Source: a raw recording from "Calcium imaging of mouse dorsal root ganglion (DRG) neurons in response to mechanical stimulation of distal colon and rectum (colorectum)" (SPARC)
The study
The authors harvest mouse colorectum with its spinal nerves and T12 to S1 DRGs, keep them in warm Krebs solution, stimulate the colorectum mechanically and chemically, and image sensory neurons in whole ganglia to map where responding cells lie.

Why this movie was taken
It is one of many recordings, not chosen for what it shows. It films a live T13 ganglion, still connected to the colorectum, from mouse 20201008 (saline group). VGLUT2 sensory neurons express GCaMP6f (brighter when calcium rises); widefield. The file name gives graded distension (steps from 15 to 60 mmHg); onset times are not recorded. "Lyr2" is not explained. Left: fluorescence as deposited, reduced in size. Right: the same field, aligned, showing each spot's rise over baseline relative to its surroundings (black none, white 8%), lightly smoothed in space and time. The right panel hides field-wide changes; focus shifts, movement or debris can light it up, and rings or crescents during tissue shifts are probably dust. The 175 frames are one in 7 of 1225, so brief events can be missed. No time stamps (complete recordings of this series last about 30 to 35 s); scale not recorded. Only a small share of a ganglion's neurons serve the colon.

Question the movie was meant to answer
Does calcium change in any neurons of this ganglion during colorectal distension, and if so which, when and how often?

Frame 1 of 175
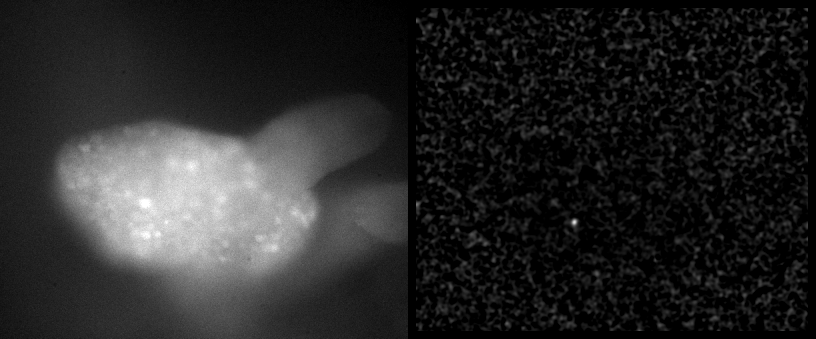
This T13 ganglion holds the cell bodies of spinal sensory neurons, each with one axon branch running to the periphery and another to the spinal cord. A minority of them innervate the colorectum. When distension stretches the gut wall, mechanically sensitive endings there fire, and spikes travelling along the axon can invade the soma, open voltage-gated calcium channels and brighten GCaMP6f. Other work shows that single spikes add small steps and trains summate, with decay over a few hundred milliseconds or longer. Stepping pressure from 15 to 60 mmHg should therefore separate low-threshold afferents from those needing noxious stretch.

At the start, the ganglion is mostly quiet. Its VGLUT2 neurons form a glowing oval with nerve or root trunks leaving at one end, and scattered somata stand out. Their steady brightness probably reflects indicator level, depth or resting calcium, so it does not mark them as active. The exception is one small, compact spot in the lower middle of the ganglion, already above its baseline and matching a small bright soma in the raw image. This neuron is probably finishing or sustaining a calcium rise. Whether it fires spontaneously or in response to distension cannot be told, because pressure onset is unknown.

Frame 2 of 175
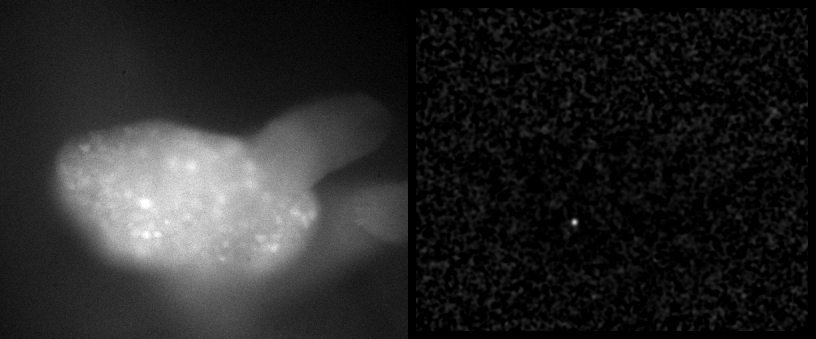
The same small neuron in the lower middle of the ganglion still holds its calcium above baseline, and no other soma has joined it. Its spot is about as strong as before and equally compact, so the signal stays within one cell body, with no sign of spread to neighbours. Sampled frames are probably about 0.2 s apart. Over so short a step, the slow tail of one spike's calcium transient, a continuing train, or simply the smoothing in time could all keep the spot bright, so repetitive firing is not yet shown.

The other VGLUT2 neurons show no resolved rise, and the faint mottling around the nerve trunk is only noise. If pressure is already up, any colonic afferents among them are silent, below threshold or too weakly driven to load the soma with calcium. If it is not, this is simply rest with one active cell.

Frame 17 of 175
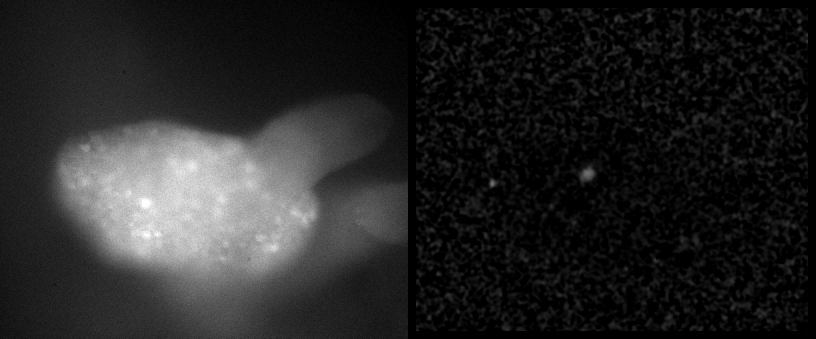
The first active neuron has gone quiet while two others have begun to raise their calcium. Its signal fell smoothly with a time constant near 2 s, with no renewed rise in the sampled frames, and is now lost in the noise. This fits firing that stopped at or before the start, followed by slow calcium clearance by pumps and mitochondria, and argues against the continuing train I left open earlier.

Near the centre of the ganglion, a second neuron switched on about a second ago and is still climbing. Its wide, soft spot probably means a soma below the focal plane, since the same position gives a compact spot in another recording of this ganglion focused differently. A third, smaller neuron toward the end away from the trunks began rising within a few tenths of a second of it. They lie far apart, so spread between neighbouring cells is unlikely. Two cells could coincide by chance, but in companion recordings the central cell (one) and the far-end cell (another) switch on within a frame or two of the same time, after the same tiny nudge of the whole ganglion. A timed stimulus, probably the first pressure step, is therefore the likelier trigger.

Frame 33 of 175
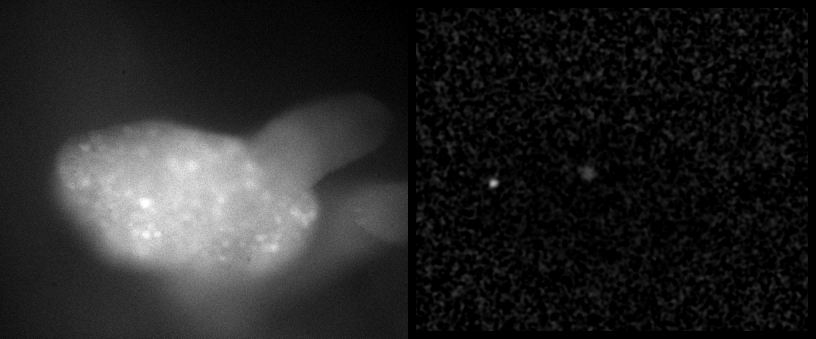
The third neuron, toward the end away from the trunks, is firing intermittently, while the second, near the centre, is clearing its calcium. The small cell's first rise was real but brief: it halved within about half a second and sank into the noise, returned weakly at the same place about half a second later, then climbed abruptly to about twice its first level and has since dimmed only a little. Such repeated rises probably mean isolated spikes or short bursts, the latest with more spikes packed together, so that calcium entry outpaces removal.

The central neuron peaked early in this interval and has declined over about 2 s without a clear new rise, as if a single bout had ended or its firing was adapting. The two cells change in opposite directions while the tissue stays still, which argues against a focus shift. Their separate time courses do not exclude a shared pressure step, because slowly and rapidly adapting afferents could differ this way. For a little over a second near the end, a faint, soft rise also appears just beyond the central neuron toward the upper edge. It is probably another soma out of focus, because the same position responds clearly in a companion recording at another focal depth.

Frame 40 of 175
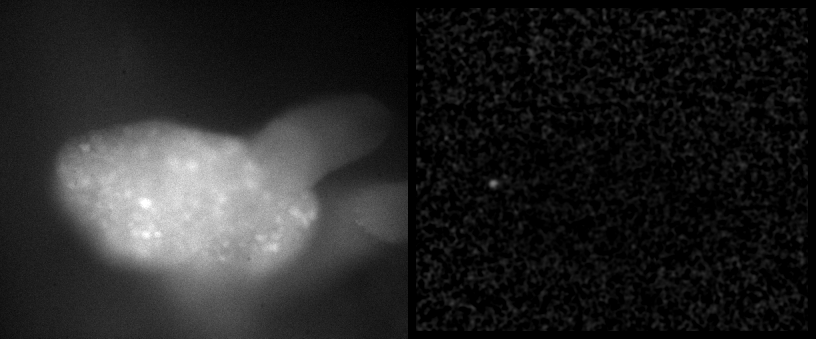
The small neuron toward the end away from the trunks probably kept firing for most of this interval and has only now slowed or stopped. Its calcium stayed high for about a second, with a modest second lift near the end of that plateau, then fell by roughly half in the last 0.4 s or so. Since this soma can shed calcium that quickly, as it also did after its first brief rise, a single early burst would hardly have held it up so long. Further spikes probably topped it up, although the lift is small and the spikes are not resolved.

The central neuron has finished clearing its calcium, sinking into the noise about midway without a new rise. Its slower fade could reflect a larger soma, with less membrane per volume to pump calcium out, or firing that tapered off. No other neuron has joined in, so if pressure is rising, it has not recruited a visible group here.

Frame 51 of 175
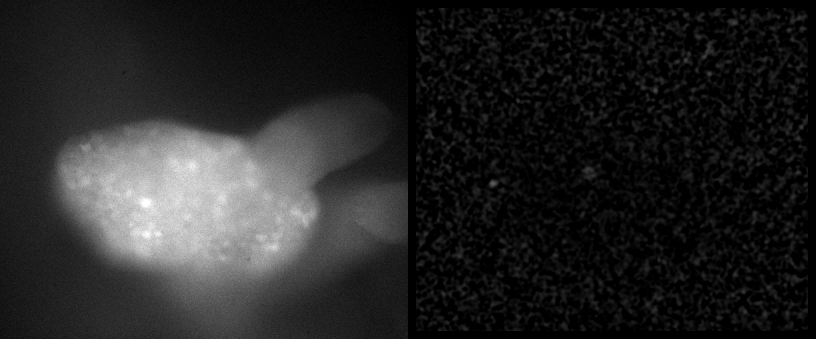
The small neuron toward the end away from the trunks has fired again rather than stopping. Its calcium dipped a little further, climbed again within about half a second, held for roughly another second and has just dropped. This cell is probably firing in repeated bouts, each topping up calcium before it clears.

At the same central position, the second neuron has also reactivated, with a weaker rise that peaked early and now holds at a slightly lower level. The two rises began within a few tenths of a second of each other, just as the whole ganglion shifted slightly and stayed displaced. A companion recording shows the same shift at the same frame, so shared drive from a timed pressure step becomes more plausible.

At that moment a fourth neuron, near the ganglion's upper edge, also fired briefly. Its signal jumped within one sampled frame, halved in about 0.3 s and was gone after about 1.5 s, and the matching place in the raw image brightened by several percent. A fast rise with an exponential tail fits one spike or a very short burst better than debris, and the shift outlasts it, so movement alone does not explain it.

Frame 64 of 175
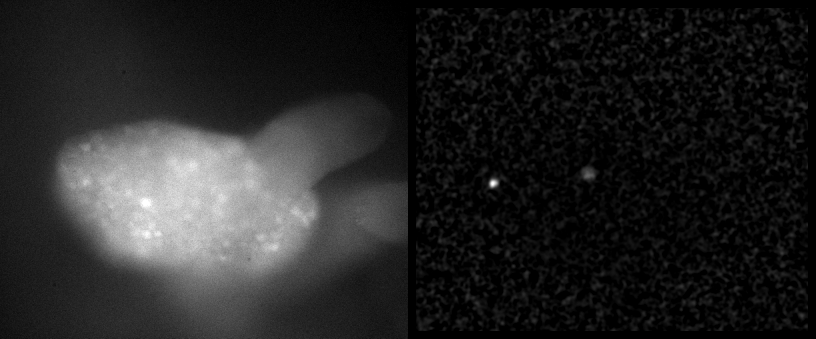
The small neuron toward the end away from the trunks has cleared its last calcium load and then fired at least two more bouts, the second building on the first. Its signal fell into the noise within about 0.4 s, reappeared weakly, rose sharply, dipped by perhaps a third and climbed to its highest level of this interval. Because the second rise began before calcium had cleared, the bouts probably summated, with entry through voltage-gated channels outrunning the pumps.

The central neuron's calcium recovered, sagged and rose again, though these swings are small. It brightened slightly ahead of the small cell at first, then both dipped and rose together. This repeated overlap modestly strengthens the case for shared drive, perhaps gut stretch or contraction, but their first peaks do not match exactly and pressure is unknown. The possible fourth neuron did not recur, and no other soma has joined in.

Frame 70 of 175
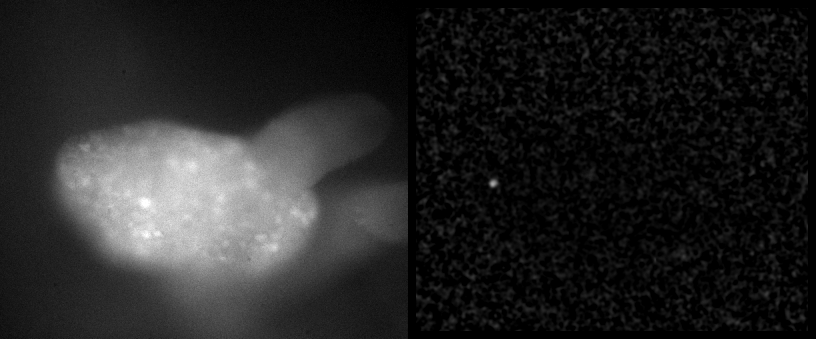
Both active neurons are now losing calcium, the central one first. The central neuron held its modest rise for about 0.4 s, then lost it over the next 0.6 to 0.8 s and is now in the noise. The small neuron toward the end away from the trunks stayed high, with a slight dip and recovery no larger than flicker, and only in the last 0.4 s or so has it dropped by about a third. Because it sheds calcium quickly once it falls, spikes probably kept topping it up while its neighbour was already clearing.

The central cell's fall begins within a few tenths of a second of the ganglion shifting back from its displaced position. Companion recordings show the same return at the same frame, so the movement probably marks the release of a pressure step, and the central cell's firing tapers with it. The staggered endings then suggest different adaptation or after-discharge rather than unrelated firing. Near the lower edge toward the trunks, a faint soft rise is only just emerging from the noise and needs to persist before it counts.

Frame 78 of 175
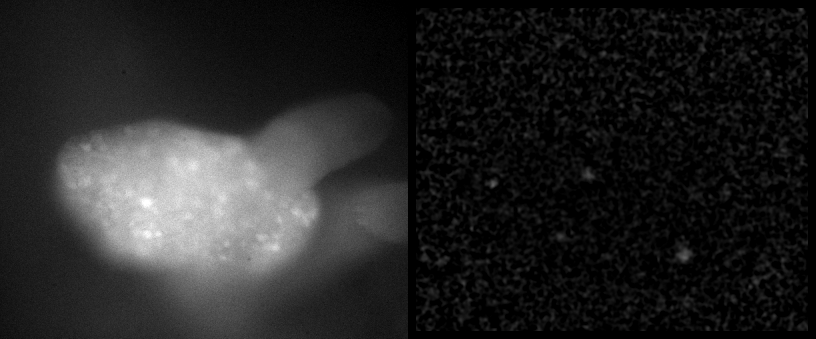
The ganglion now shows its broadest activity so far, as one neuron loads calcium and three others rise alongside it. The first lies near the lower edge toward the trunks, among a group of bright somata. Its signal was weak at the start, climbed over about a second and is still up. That gradual build-up suggests a sustained spike train whose calcium steps summate. Its broad, uneven spot could mean a large or deep soma, or two adjoining cells. Its rise was already under way when the ganglion shifted.

Early in the interval the whole ganglion moved again, further than before and at the same moment as in companion recordings. A few tenths of a second later the central neuron began to reload, and the far-end cell, which had lost about half its signal or more, recovered partly before dimming again. A compact, fainter rise then appeared in the lower middle. It lies clearly apart from the first active cell, so it is a different neuron. This clustering after a time-locked movement favours shared gut drive for the central cell and perhaps its companions, though not for the slow lower-edge cell. The movement could exaggerate rises near bright somata, but most of them did not brighten.

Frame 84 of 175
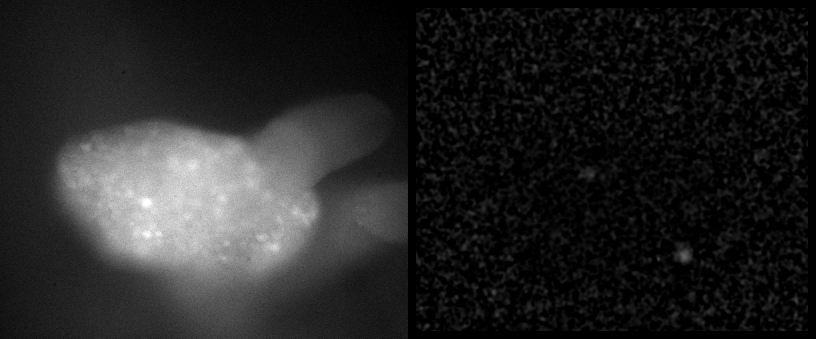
The ganglion's broader activity has narrowed within about a second to two loaded neurons, one near the lower edge toward the trunks and the central one. The lower-edge cell's signal stays near its earlier level throughout, with changes no larger than flicker. Spikes are probably still arriving about as fast as pumps and mitochondria remove calcium. A large soma clearing slowly could look similar, though a steady level fits ongoing firing better than a decay.

The central neuron's calcium has slipped by about a quarter in the last 0.4 s or so but remains clearly above the noise, so it has slowed rather than stopped. The small neuron at the far end cleared within about 0.6 to 0.8 s, at much the same rate as after its earlier bouts. The faint second neuron in the lower middle sank back within about 0.4 s, consistent with a few spikes only. The ganglion remains displaced while two cells stay loaded and two clear, so the endings do not follow the movement. Separate spike trains fit best, with shared gut drive still possible if the afferents adapt at different rates.

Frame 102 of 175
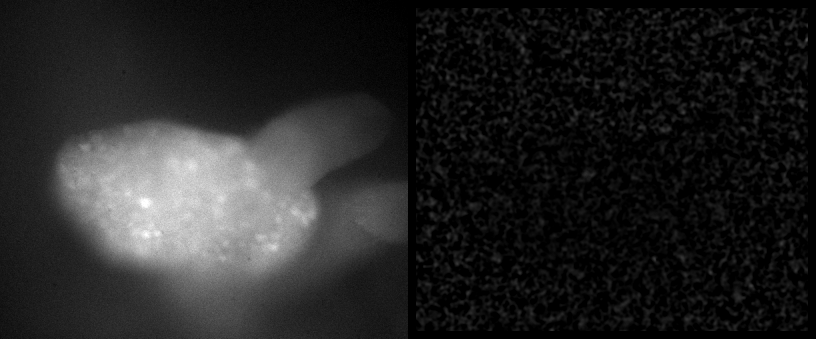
The ganglion has fallen nearly quiet, after the lower-edge, central and upper-edge neurons all raised their calcium during this interval. The neuron near the lower edge toward the trunks peaked early, held for nearly 2 s, then fell by more than half over about 1.5 s to a faint remainder. Its bout has lasted roughly 6 s, and the gradual decline fits firing that tapered off, slow clearance, or both.

The central neuron, which had only sagged, rose again over about 1.5 s while the lower-edge cell was still high. Both then declined, the central one falling fastest just as the ganglion shifted back toward its earlier position. Companion recordings show this return at nearly the same time, so the central cell probably slows because a pressure step was released. The far-end neuron showed no matching rise, so whatever drives the central cell does not recruit it every time.

The neuron near the upper edge fired again at the same place: its signal climbed in about half a second, halved within about 0.4 s and was gone after about 1.5 s. A second transient of the same size and shape makes it a genuine, briefly firing neuron rather than debris. The quiet therefore looks more like a pause after pressure release than a chance lull.

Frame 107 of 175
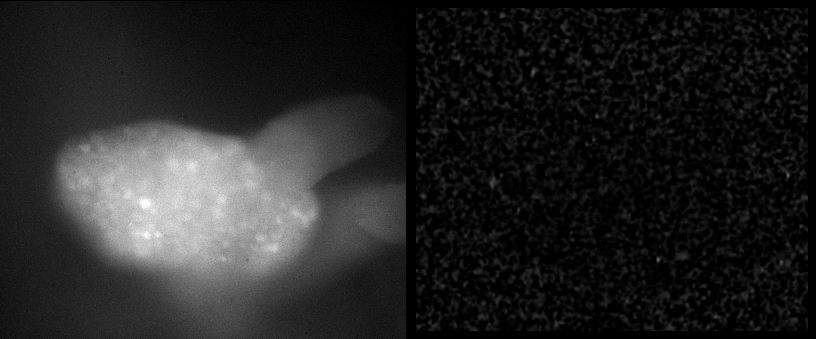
The ganglion stays essentially quiet for about another second, then one neuron begins to stir as the tissue moves. The central and first active cells are in the noise, and the lower-edge cell keeps only a faint remainder of its last load, so the pause in firing is lasting.

In the last 0.2 to 0.4 s, tiny sharp specks appear almost together, several of them beyond the ganglion where there are no somata. That pattern fits the preparation shifting relative to fixed dust, not neurons firing, so I would also discount the speck near the ganglion's lower edge. The whole ganglion is indeed displaced, in a new direction, and two companion recordings show the same displacement within a frame or so of this time. Handling or stray fluid flow would not repeat so exactly, so a programmed pressure step tugging on the attached nerves is the likeliest cause, although no pressure trace confirms it.

One softer, very faint spot at the far-end neuron's position shows only now, during this shift. It might be that cell starting to fire, but needs to persist before it counts.

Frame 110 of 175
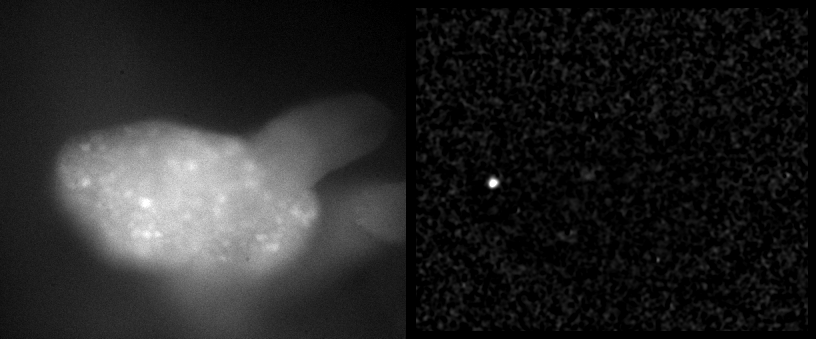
The neuron toward the end away from the trunks is loading calcium fast, which ends the ganglion's pause. The faint spot I wanted to see persist was therefore a real onset: it strengthened at every step over about 0.6 s to about the 8% display ceiling, staying compact, and in the raw image its small soma brightens by about 16% against its surroundings. It lies exactly where the repeatedly active far-end cell fired, so this is a new, stronger bout of the same neuron. The dust specks from the tissue shift did not grow with it, so movement is an unlikely cause. Several closely spaced spikes probably opened voltage-gated channels faster than the pumps could clear calcium, although temporal smoothing blurs the true rise.

In the last 0.2 to 0.4 s, faint, soft rises appear at the central neuron and at the second lower-middle neuron, the one beside the first active cell, both just above the noise. The far-end and central cells thus switch on within about 0.6 s of the shift. In companion recordings the far-end cell also switches on within a frame of this moment, and the central cell soon after, which strongly supports a shared, timed drive such as a pressure step.

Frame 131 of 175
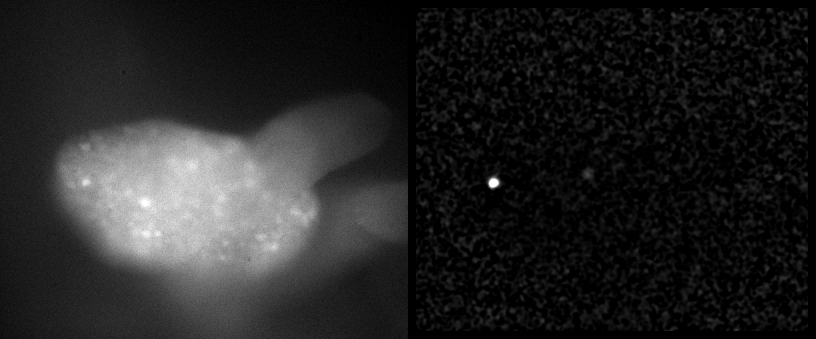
The neuron toward the end away from the trunks is holding a large calcium load for about 4 s, longer and higher than any earlier bout of this cell. The display ceiling hides its course, but in the raw image the soma climbs for another 1.5 s to about 24% above its surroundings, then stays within a few percent of that level. Since the same cell earlier lost half its signal within about 0.6 s of falling, a single burst cannot easily explain such persistence. A sustained train, with calcium entry matching removal, is more probable. A lasting calcium rise in a stressed cell could look similar.

The central neuron rose within about 0.6 s, eased back and then held a plateau until the end, well above the noise and about as strong as in its recent bouts, so it is also firing steadily. The second lower-middle neuron peaked after about 0.8 s, sagged, lifted once more and faded after about 3 s in all. All three were active together while the ganglion stayed displaced, which favours a shared drive such as strong distension with different rates of adaptation. Without a pressure record, intrinsic firing is not formally excluded.

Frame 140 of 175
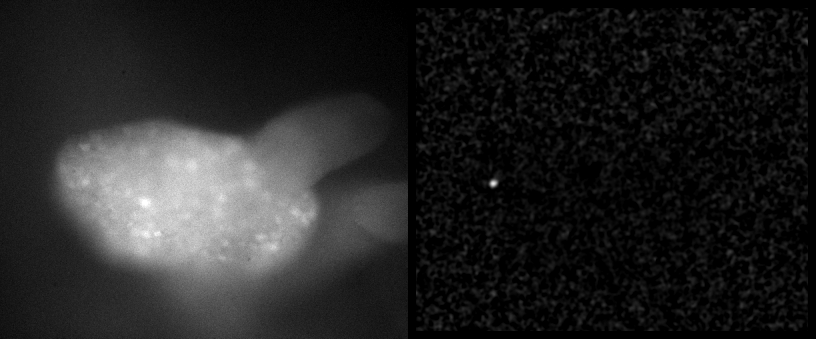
The neuron toward the end away from the trunks is now unloading its calcium, about 6 s after this bout began. Its signal shrinks at nearly every step over roughly 1.8 s and drops below the display ceiling near the end, while its soma in the raw image loses more than half its rise and neighbouring somata do not dim. This recovery makes the lasting calcium rise of a stressed cell, which I left open, less likely.

The decline is smooth, with no renewed rise, so spikes have probably become sparse or stopped, leaving pumps and mitochondria to win. The signal halves in about 1.2 s, roughly twice as long as after this cell's smaller bouts. A heavy load can slow recovery, because mitochondria that took up calcium release it gradually, but tapering firing could look the same.

The central neuron's rise collapsed within about 0.4 s at the start, so both cells let go within a few tenths of a second of each other, just after the ganglion moved back. Companion recordings show the same return within a frame. Release of a pressure step therefore explains the joint ending better than adaptation or the end of an intrinsic bout, though pressure itself is not recorded.

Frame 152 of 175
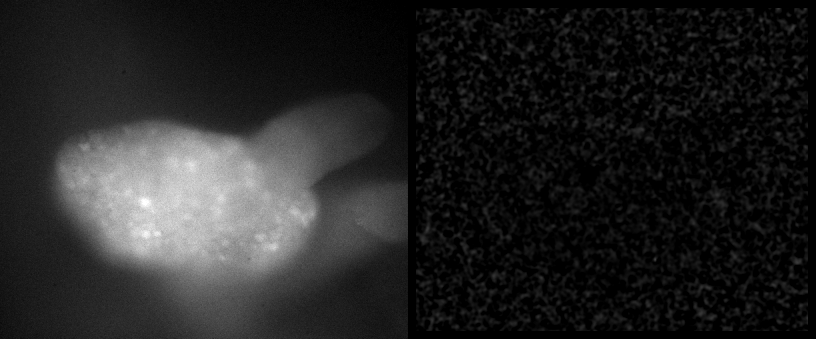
The neuron toward the end away from the trunks has finished unloading its calcium, and the ganglion is quiet again. Its signal falls almost steadily, roughly halving every 0.7 to 1.1 s, and is lost in the noise after about 2 s. The drops shrink as the signal does, which fits pumps and mitochondria removing calcium in proportion to what remains, with little or no further entry. That makes stopped firing more likely than a slowly tapering train, although sparse spikes would be hard to see. From a matching level, this fade is about one and a half times as slow as after this cell's smaller bouts. In other DRG neurons mitochondria contribute to recovery when calcium loads are large [PMC6709205], so slow return of stored calcium could explain it, as could a few late spikes.

The whole bout lasted about 8 s, the longest of this cell's bouts. No other soma shows a convincing rise. The end of distension would leave this silence, and the tissue has stopped jumping, but an intrinsic pause is not excluded.

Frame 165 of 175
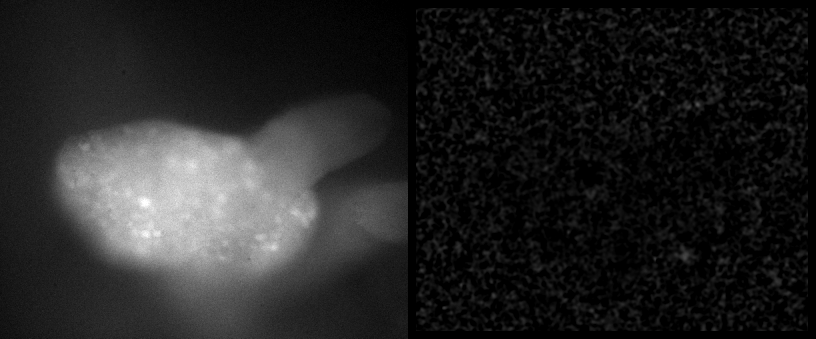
The ganglion stays silent for roughly another 1.5 s. Then the neuron near the lower edge toward the trunks probably begins to load calcium again. Among the bright somata there, a soft rise emerges about 0.8 s before the end and strengthens slightly, still present in the last two sampled frames. It is much weaker than this cell's earlier bout of about 6 s, so a few spikes, or the start of a slow train, would explain it. If the bout is real, this cell has fired twice, with onsets about 17 s apart.

The central neuron itself shows nothing: a very faint patch lies beside it rather than on it and is hardly above noise. The single bright speck along the upper nerve trunk is too brief to count. The far-end neuron remains quiet, so its large bout and this new rise do not overlap. The tissue is also still, with none of the jumps that accompanied the other cells' bouts. That favours spontaneous or delayed firing in the lower-edge cell over the drive that the central and far-end cells seem to share.

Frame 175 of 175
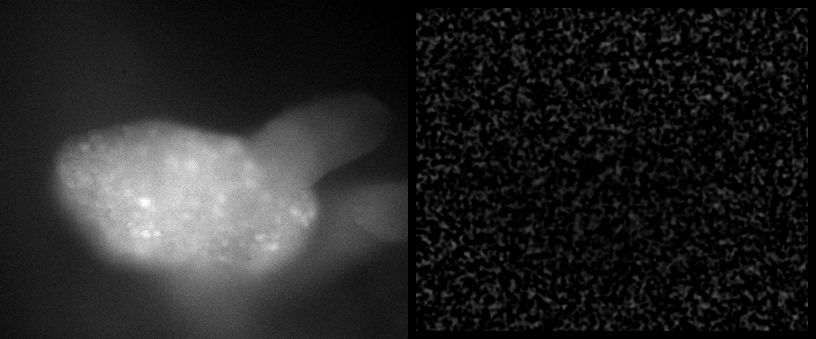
The neuron near the lower edge toward the trunks completes a second, weaker bout, and the ganglion ends with no soma clearly above baseline. Its calcium strengthens at the same place for about 0.6 s, confirming the onset I called probable, then fades over roughly a second. It is nearly lost in the last frame, where stronger noise could hide a weak remainder. With about 2.5 s above the noise against 6 s or more before, this cell probably fired fewer spikes. The first active neuron, in the lower middle, also rises weakly for about a second, perhaps with a few spikes. The central and far-end neurons stay silent.

Overall, calcium changed at no fewer than six positions: the first cell, a second lower-middle cell beside it, the upper-edge cell twice, the lower-edge cell twice, and the central and far-end cells repeatedly. Most somata stayed quiet, as expected if few serve the colon. The central cell followed the ganglion's repeated shifts, which recur at the same times in companion recordings, so it is probably distension-driven; the far-end cell's large bout fits too. The others show no such lock, and without a pressure record the link remains an inference.

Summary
A T13 ganglion holds the somata of sensory neurons whose endings lie in peripheral tissue, the colorectum for a few. Spikes reaching a soma can open calcium channels and brighten GCaMP6f; pumps and mitochondria then restore calcium. Times assume about 0.19 s per sampled frame.

One small lower-middle neuron began with raised calcium and cleared within about 3 s. From about 2 s, a central neuron ran four bouts, sagging near 8, 14 and 20 s and ending near 25 s. A far-end neuron (away from the trunks) fired shorter bouts until about 15 s, then made the largest rise, from 20 s, lasting about 8 s including recovery. A lower-edge neuron near the trunks loaded calcium from about 13 to 19 s and weakly again from about 31 s. An upper-edge neuron gave two brief transients, and a second lower-middle neuron rose near 15 and 21 s. The ganglion also shifted slightly, in steps, until about 25 s, and ended quiet.

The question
Yes for calcium change; probably yes for distension in two cells. Six positions changed clearly: the first lower-middle cell (frames 1 to 17, faintly 166 to 171); the central cell (four bouts, about 12 to 40, 43 to 71, 76 to 103, 108 to 133); the far-end cell (several bouts between 13 and 82, then 107 to 152); the upper-edge cell (41 to 48, 89 to 96); the second lower-middle cell (77 to 80, 110 to 126); and the lower-edge cell (about 68 to 102 and 161 to 174). Counts are minimal because frames were skipped. The ganglion's shifts near frames 41, 65, 73, 97, 106 and 130 recur almost unchanged in another recording of this ganglion, and most of them in a second. They look like 5-s pressure steps with short gaps, as this preparation has used [PMC6513768], with the first step near frame 8. The central neuron rises and falls with them, and does so in another recording too, so it behaves like a low-threshold afferent. The far-end neuron's strongest bout falls in the fourth step in all three recordings. The other cells show no clear lock. No pressure trace confirms the schedule, and no undistended recording of this ganglion was available.

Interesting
1. The central neuron answered every presumed step, yet its calcium did not grow with pressure. It may saturate, adapt, or sit out of focus. I am fairly sure of the timing, less of the pressure values. Synchronised pressure recording with steps in random order would test it.

2. The far-end neuron was strongest in the presumed fourth step, but skipped the third here and nearly skipped the second in another recording. Its threshold may lie near these pressures, or gut contractions may add to the stretch. This is a guess. Repeated single steps with gut movement recorded, then with contraction blocked, would separate them.

3. After the far-end neuron's large load its signal halved in about 1.2 s, against about 0.6 s after small ones; from matching levels the gap is only about one and a half fold. Mitochondria returning calcium, or late spikes, could explain this. I am fairly sure of the modest difference, not the mechanism. Fixed spike trains with and without blocked mitochondrial uptake would test it.

